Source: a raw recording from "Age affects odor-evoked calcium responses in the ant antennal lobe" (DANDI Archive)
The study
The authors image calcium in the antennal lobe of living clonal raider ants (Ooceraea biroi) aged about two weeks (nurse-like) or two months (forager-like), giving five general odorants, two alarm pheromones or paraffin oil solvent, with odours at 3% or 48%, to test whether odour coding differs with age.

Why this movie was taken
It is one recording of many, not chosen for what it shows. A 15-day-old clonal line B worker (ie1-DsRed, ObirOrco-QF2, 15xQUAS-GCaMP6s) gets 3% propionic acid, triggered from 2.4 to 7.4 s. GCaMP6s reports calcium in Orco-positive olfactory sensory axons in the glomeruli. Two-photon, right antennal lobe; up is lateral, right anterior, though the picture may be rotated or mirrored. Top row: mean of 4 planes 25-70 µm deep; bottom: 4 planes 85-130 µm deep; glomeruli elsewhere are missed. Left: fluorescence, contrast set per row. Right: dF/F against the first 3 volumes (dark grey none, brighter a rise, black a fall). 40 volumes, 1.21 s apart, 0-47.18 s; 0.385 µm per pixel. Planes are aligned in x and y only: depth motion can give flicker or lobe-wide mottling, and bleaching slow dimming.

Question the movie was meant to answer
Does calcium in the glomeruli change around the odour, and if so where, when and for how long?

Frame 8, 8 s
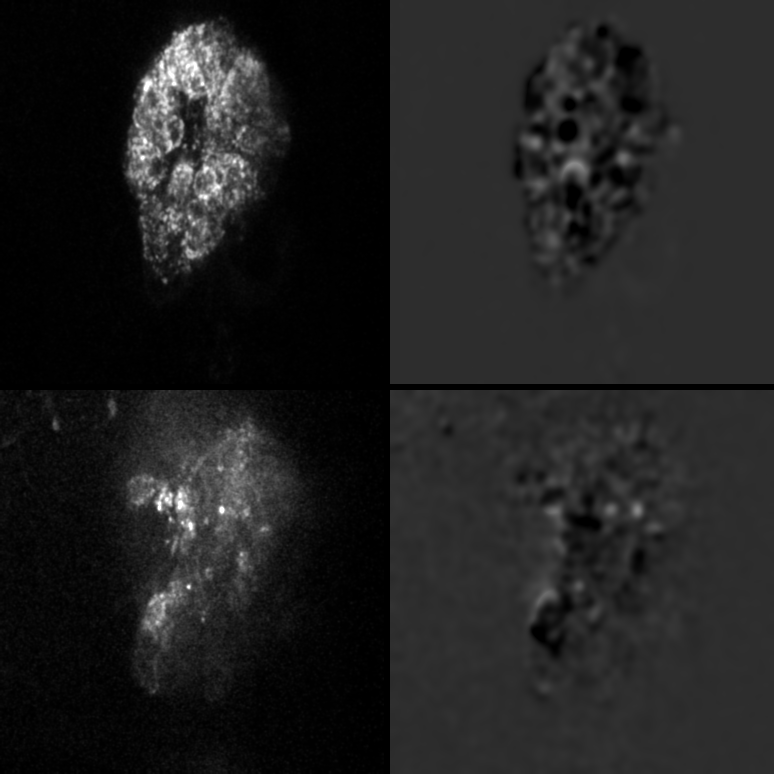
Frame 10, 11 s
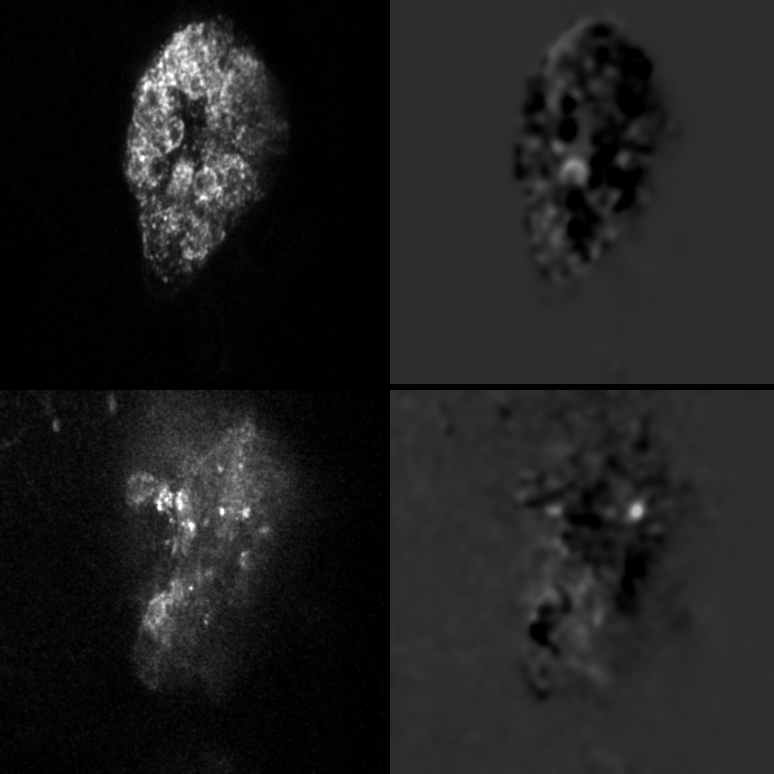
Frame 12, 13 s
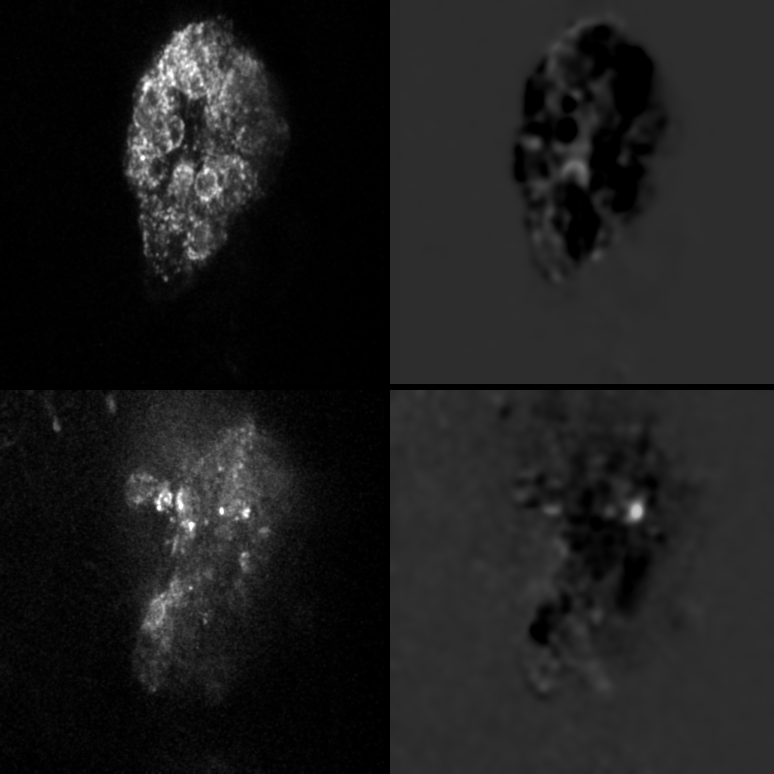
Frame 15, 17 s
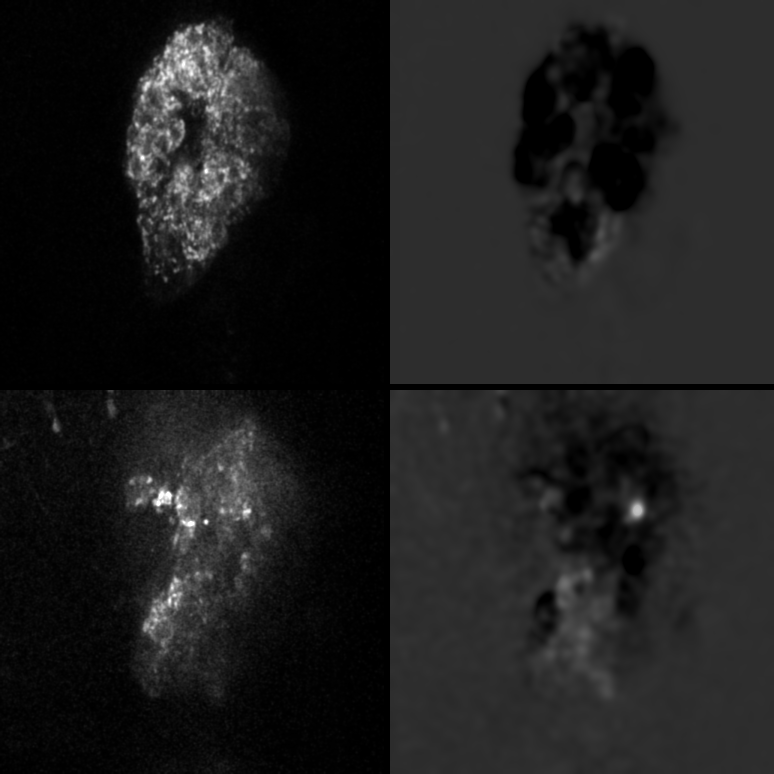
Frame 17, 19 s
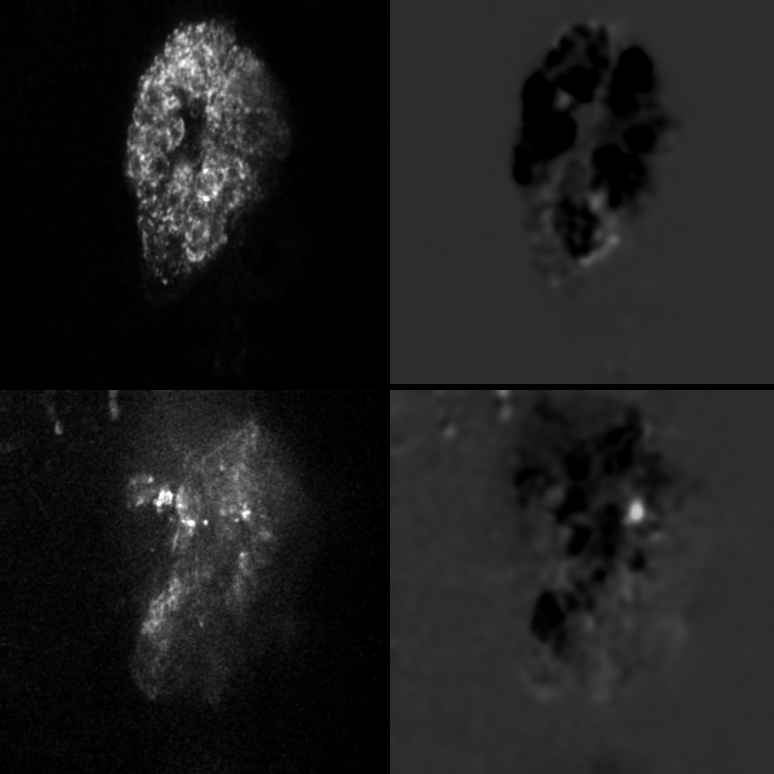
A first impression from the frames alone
One odour pulse is followed by a broad, slowly reversible loss of terminal signal instead of glomerular activation. Seen: the shallow lobe stays within about 3% of its start until 6 s, then falls to about 21% down by 13 s while glomerular outlines hold. It is about 22% down at the starting depth at 17 s and about 10% down there at 35 s. Depth offset and bleaching alone do not give a delayed fall that reverses at a matched section. My notes' summary reports a similar map in a second recording of this odour. Established: some fly odours suppress constitutive receptor firing, interneurons can inhibit sensory terminals presynaptically, and GCaMP dims in an acidified cytosol. Inference: propionic acid lowers tonic input to many glomeruli at once, so the code here may be a pattern of decreases.

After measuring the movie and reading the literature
Propionic acid dims most imaged ant smell-nerve endings
In 4 of 4 recordings from young ants, a five-second puff of propionic acid was followed by a 14-20% average drop in the calcium-reporter signal of shallow smell-nerve endings, in a patchy pattern that repeated from puff to puff; whether calcium itself fell is untested.

The tests that would settle the cause could not be run: no solvent trial, pH reporter, spikes or drugs. What follows is a change in fluorescence; calcium is an inference.

After 3% propionic acid most imaged olfactory terminals of this ant dimmed. The shallow lobe stayed within about 3% until 7 s, was 19% down at 13 s, 23% down at 17 s, and 6% down by 47 s. All 52 of 52 shallow glomerulus-sized tiles fell more than 5%, and 50 of 52 when volumes were compared at matched depth. A strict noise test passes only 30 of 52, because early focus shifts widen the baseline. The focus-shift map barely resembles the fall map (r 0.16).

The fall occurs in 4 of 4 propionic recordings, probably two ants: 52/52, 53/54, 41/51 and 41/48 shallow tiles. Ethylpyrazine in the same ant gives 10 of 61. 4-methyl-3-heptanol is a less clean control: 26 of 49 tiles fell more than 5%, though the mean was -5% against -12 and -15% for propionic acid at matched depth under the other id. Recovery is clear only in the main movie.

The loss is patchy, from -31 to -7%, and the patches repeat in both same-subject pairs: partial r 0.77 and 0.83, against -0.22 to 0.21 with other odours or late dimming; 0.88 and 0.84 with depth-matched maps. Similarity between subjects is not beyond chance reach after detrending, and deep maps repeat less well. A few spots rise, so 'instead of activation' overstates it. Four-plane averaging and smoothing prevent assigning the loss to single glomeruli, but do not create the mean fall.

The best reading is a broad, graded drop in resting calcium through reduced tonic firing or presynaptic inhibition, about 0.55. Acid dimming GCaMP directly is the main rival, about 0.25; patchiness and perfused buffered saline argue against its simplest form only.

The source paper reports a 'very small negative deflection' to this odour in two of six focal glomeruli of young ants, and activation of a third. Left as new are the breadth, grading and repeatability at 3%. Its maximum projections and positive threshold would hide decreases, although Figure S3B, unseen, may contain them. Flies show odour-silenced constitutive receptors with reduced GCaMP and acetic-acid-driven chloride entry in antennal Orco neurons; Camponotus projection neurons show slow inhibitory responses. This is a broader case of a known kind, worth a solvent-controlled analysis of the existing data.

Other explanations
Acidification of cytosol or saline dimming GCaMP without a calcium change: fits an acid, breadth and slow recovery. Against: perfused buffered saline, odour aimed at the antennae; uneven loss (-31 to -7%) and some rises. Not excluded, since buffering and resting calcium could pattern it. About 25%.
Bleaching or laser drift: the 4-methyl-3-heptanol movie dims slowly to -15 to -17% by 47 s, so late deficits elsewhere may be partly drift. It is only -3 to -10% over 10-18 s, its late map does not match (partial r 0.04 and 0.17), and the main movie recovers. About 5% for the early fall.
Airflow or solvent: two other odours through the same valves lack a comparable fall, and the authors say each ant had constant baseline to paraffin oil. Not tested here. About 5%.
Focus, projection or averaging: 4 planes are averaged and the dF/F is smoothed, so single glomeruli cannot be isolated and in-plane mottling is partly focus. These do not give the mean fall at matched depth. Matching uses only pattern, so a small residual depth offset remains. About 5%.
Remaining about 5%: unknown. Central presynaptic versus peripheral (receptor or ephaptic) suppression are versions of the main explanation; undetermined.

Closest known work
Nearest: PMC11265976 (opened; source). Same dataset and odour; small negative deflections in two focal glomeruli. Left as new: the decrease covers most of the imaged lobe at 3%, is graded across it, and its map repeats between trials.
PMC6957311 (opened, passages): Drosophila Orco neurons with a chloride sensor; acetic acid raises Cl- strongly at the antennal tip without significant Ca2+ responses, and odours evoke inhibitory maps in OSN terminals. Differs: fly, chloride, no broad calcium fall in the passages read.
PMC5676773 (opened, passages): fly odours reduce constitutive receptor activity and basal firing, confirmed with GCaMP6m in glomeruli. Differs: single restored receptor classes, no propionic acid in the passages read.
PMC2841603 (opened, passages): Camponotus fellah projection neurons, 12% of odour responses inhibitory and slower. Differs: second-order neurons, few glomeruli; the 11 odours were aldehydes, ketones and alcohols.
PMC4994068 (search abstract only): presynaptic GABA receptors shape fly OSN terminals.
PMC10334690 (guessed id for the group's earlier paper): not in the open collection, so unchecked.

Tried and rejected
Autofluorescent streaks outside the lobe as a calcium-free control: too noisy (scatter of tens of percent). Off-lobe background: fell 2-9% in propionic movies but 4-8% with 4-methyl-3-heptanol, and contains scattered lobe light. Deep hot spot as a reproducible excited glomerulus: about +110% here, at most +16% at the registered site in trial 2, so not claimed. Brightness dependence: map versus log baseline r 0.06-0.17 in propionic movies. Conserved map across subjects: raw or matched r 0.46-0.53, but 0.28-0.36 after detrending, around the null limit, so not claimed. Positive control: the same tiles find ethylpyrazine's deep excitation (52 of 57 rise more than 5%). The two recordings under another id are treated as one ant from anatomy (r 0.91), an inference.

